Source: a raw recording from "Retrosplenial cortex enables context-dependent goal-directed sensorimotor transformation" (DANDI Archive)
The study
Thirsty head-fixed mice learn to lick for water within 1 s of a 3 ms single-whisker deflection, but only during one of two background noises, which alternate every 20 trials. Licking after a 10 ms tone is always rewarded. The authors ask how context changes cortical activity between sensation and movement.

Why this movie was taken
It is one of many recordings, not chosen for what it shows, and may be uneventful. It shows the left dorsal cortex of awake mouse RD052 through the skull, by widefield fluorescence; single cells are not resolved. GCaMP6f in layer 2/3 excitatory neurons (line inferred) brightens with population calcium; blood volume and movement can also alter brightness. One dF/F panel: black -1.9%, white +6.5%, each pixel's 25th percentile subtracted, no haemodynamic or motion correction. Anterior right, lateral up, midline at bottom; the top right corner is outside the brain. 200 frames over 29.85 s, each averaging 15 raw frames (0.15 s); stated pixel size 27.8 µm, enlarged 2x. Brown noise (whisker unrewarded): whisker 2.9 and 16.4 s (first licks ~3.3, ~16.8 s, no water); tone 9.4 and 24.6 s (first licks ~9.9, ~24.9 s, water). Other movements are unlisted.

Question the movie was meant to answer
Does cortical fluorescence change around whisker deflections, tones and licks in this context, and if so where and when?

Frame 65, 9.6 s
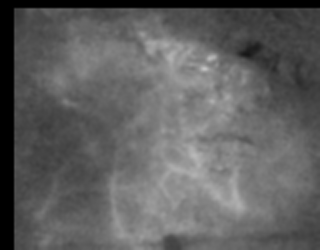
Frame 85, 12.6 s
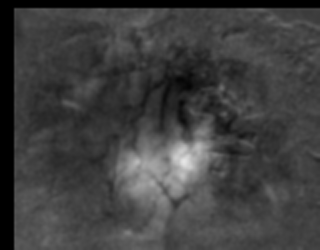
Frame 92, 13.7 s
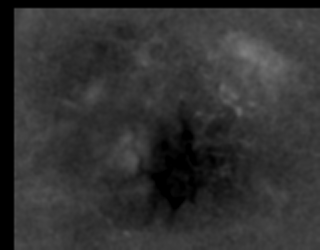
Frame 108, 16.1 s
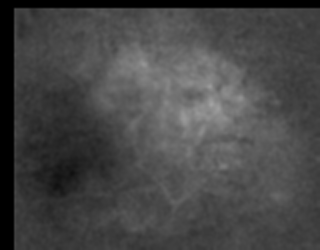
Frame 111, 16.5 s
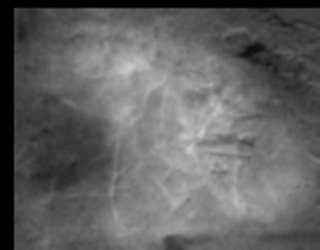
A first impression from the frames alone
One compact focus re-ignites at the same place alone and inside larger flares. Seen: the isolated spot at 9.3 s, a lobe of the flare at 12.8 s, a remnant at 13.5 s, a secondary peak at 17.9 s, a lobe at 27.2 s, a faint remnant at 28.1 s and a bright point at 29.9 s all fall at nearly the same site; a weak glow lies nearby at 22.1 s. The notes treat these as separate events. Inference: a fixed cortical node may start or outlast the larger central-medial events, as hubs do in spontaneous cortical activity. It appears with and without a listed cue or lick, so it probably follows body state, such as trunk or hindlimb posture. Rival: a gap between pial vessels that always looks bright because less blood covers it.

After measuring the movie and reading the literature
One small cortical spot keeps brightening in place
In one awake mouse, a patch about a quarter of a millimetre wide near the brain's midline brightened at nearly the same place in five separate episodes of a 30-second clip, once clearly on its own, and again in a second clip, but it did not usually start the larger bursts around it.

Two limits come first. Blood correction and body video, which could settle the cause, are not available, and timing goes against the idea that this patch starts larger flares.

A small patch near the midline of one mouse's left cortex brightens repeatedly at nearly the same place. The reader's seven sightings are real but form five episodes; one of the five, at 9.15 s, is clearly isolated. Four of five episodes include a fit within 2 pixels (about 30 µm) of (143,190); other fits are 4-6 pixels off and two failed. I chose those frames by eye. With the site fixed in advance, a second recording of the same mouse, aligned by vessels to within a pixel, again shows clustering there: 6 episodes against 1.7 expected. Its best event, at 6.3-6.45 s, is a compact 2.5% spot that fades within about 0.45 s; other fitted events there are 3-8 pixels off.

Local calcium activity is the best reading of the clean events. At 9.15 s the site rises 1.9% in one 0.15 s frame while neighbouring sites hardly change, before the tone at 9.4 s. Vessel gaps and fixed optical gain explain that poorly. The single GFP movie has 2 fast round transients against 38-76 in GCaMP movies, but it is one mouse, not matched for movement. Against this reading, site contrast correlates 0.47 with vessel darkness, and two of five episodes fall in dark-vessel phases, some with visible movement edges. Blood or movement may shape those. My corner motion index missed edges plain to see at 27.15 s, so I do not rely on it.

The patch precedes one flare, with the tone in between, and elsewhere rises with or after its neighbours. The measured lags are below one frame and count as zero. Nor is the patch special: other places recur in up to 10 episodes, so I cannot call it a hub. No matching site was established in the other mice.

The hindlimb or trunk label is extrapolated from supplied atlas points, and a link to posture is untested. The source paper analyses stimulus-aligned averages and 1-mm regions and, in the passages read, does not describe such foci. Its nearest relative, PMC7026117, describes spontaneous activity resembling limb and whisker responses. What remains new is modest: a small focus recurring in place, in single events, in two short clips from one mouse.

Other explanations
1) Blood: a gap between pial vessels, or blood darkening the surround. Plausible for the remnants at 13-13.5 and 28 s; RD039 shows vessel-bounded islands in such phases. Hard to square with the rapid isolated rise at 9.15 s. About 18% as the cause of all events.
2) Fixed optical gain. Site/ring ratio is 1.1-1.3 in several large-flare frames, 1.6-1.8 in some others, about 3 at 9.15-9.3 s; contrast against ring r=0.10. Unlikely, about 4%.
3) Movement. No relief edges seen at 9.15-9.3 s or in RD052b frame 44. My corner motion index is not a valid exclusion: it is low (0.32) at 27.15 s, where edges are plain to see. About 6%.
4) Hub that ignites flares: 1 of 5 episodes precedes one. About 4%.
5) Cue-evoked spot: the clean 9.15 s event precedes the tone. About 3%.
These overlap; rival 4 is a sub-case of real activity.

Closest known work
Nearest: PMC7026117 (opened by keyword): spontaneous depolarisations resembling forelimb, hindlimb and whisker evoked maps, under anaesthesia and in a subset in quiet wakefulness. Same: repeating spontaneous activity at fixed somatosensory sites. Differs: voltage dye, templates, wider regions. Left as new: a smaller focus at one place in two calcium recordings of one mouse, in single unaveraged events.
PMC5328594 (opened by keyword): GCaMP spontaneous motifs in awake mice, hindlimb and trunk S1 listed, limb twitches noted; spike-triggered averages.
PMC6814845 (opened by keyword): hindlimb nerve ligation, voltage dye, functional connectivity.
PMC12119086 (opened by keyword): GFP signals from blood, spatially uneven; supports the blood rival.
PMC10097678 (abstract only): widefield map of forelimb proprioception.

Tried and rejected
Fixed gain and consistent lead: not supported. Uniqueness: rejected; best clusters elsewhere have 10 episodes, (175,173) in the main movie and (191,152) in RD052b, against 7 and 6 here; some are vessel or edge fragments. Same site in other mice: RD056 has spots at (132,178), 172 µm, and (150,181), 457 µm, but 0 at the site; no homology claimed. Corner motion index: failed its own check (27.15 s). Fast-event counts include vessel and motion fragments, so they are upper bounds.
Processing: the 25th-percentile subtraction is constant in time and cannot make a transient. Smoothing (0.8 px) is far smaller than the spot. Averaging 15 raw frames hides order within 0.15 s. The display clips: (175,172) and (191,151) sit at the black limit (-3.1%) in RD052b frame 40, so neighbours' early values there are bounded. The clip is 3,000 of 523,047 raw frames (0.6%), so recurrence rates cannot be generalised. The stated scale looks small for the atlas spacing supplied (inference), so widths in µm may be low.
Not run for lack of calls: a matched comparison with other vessel gaps, and per-flare onset maps.

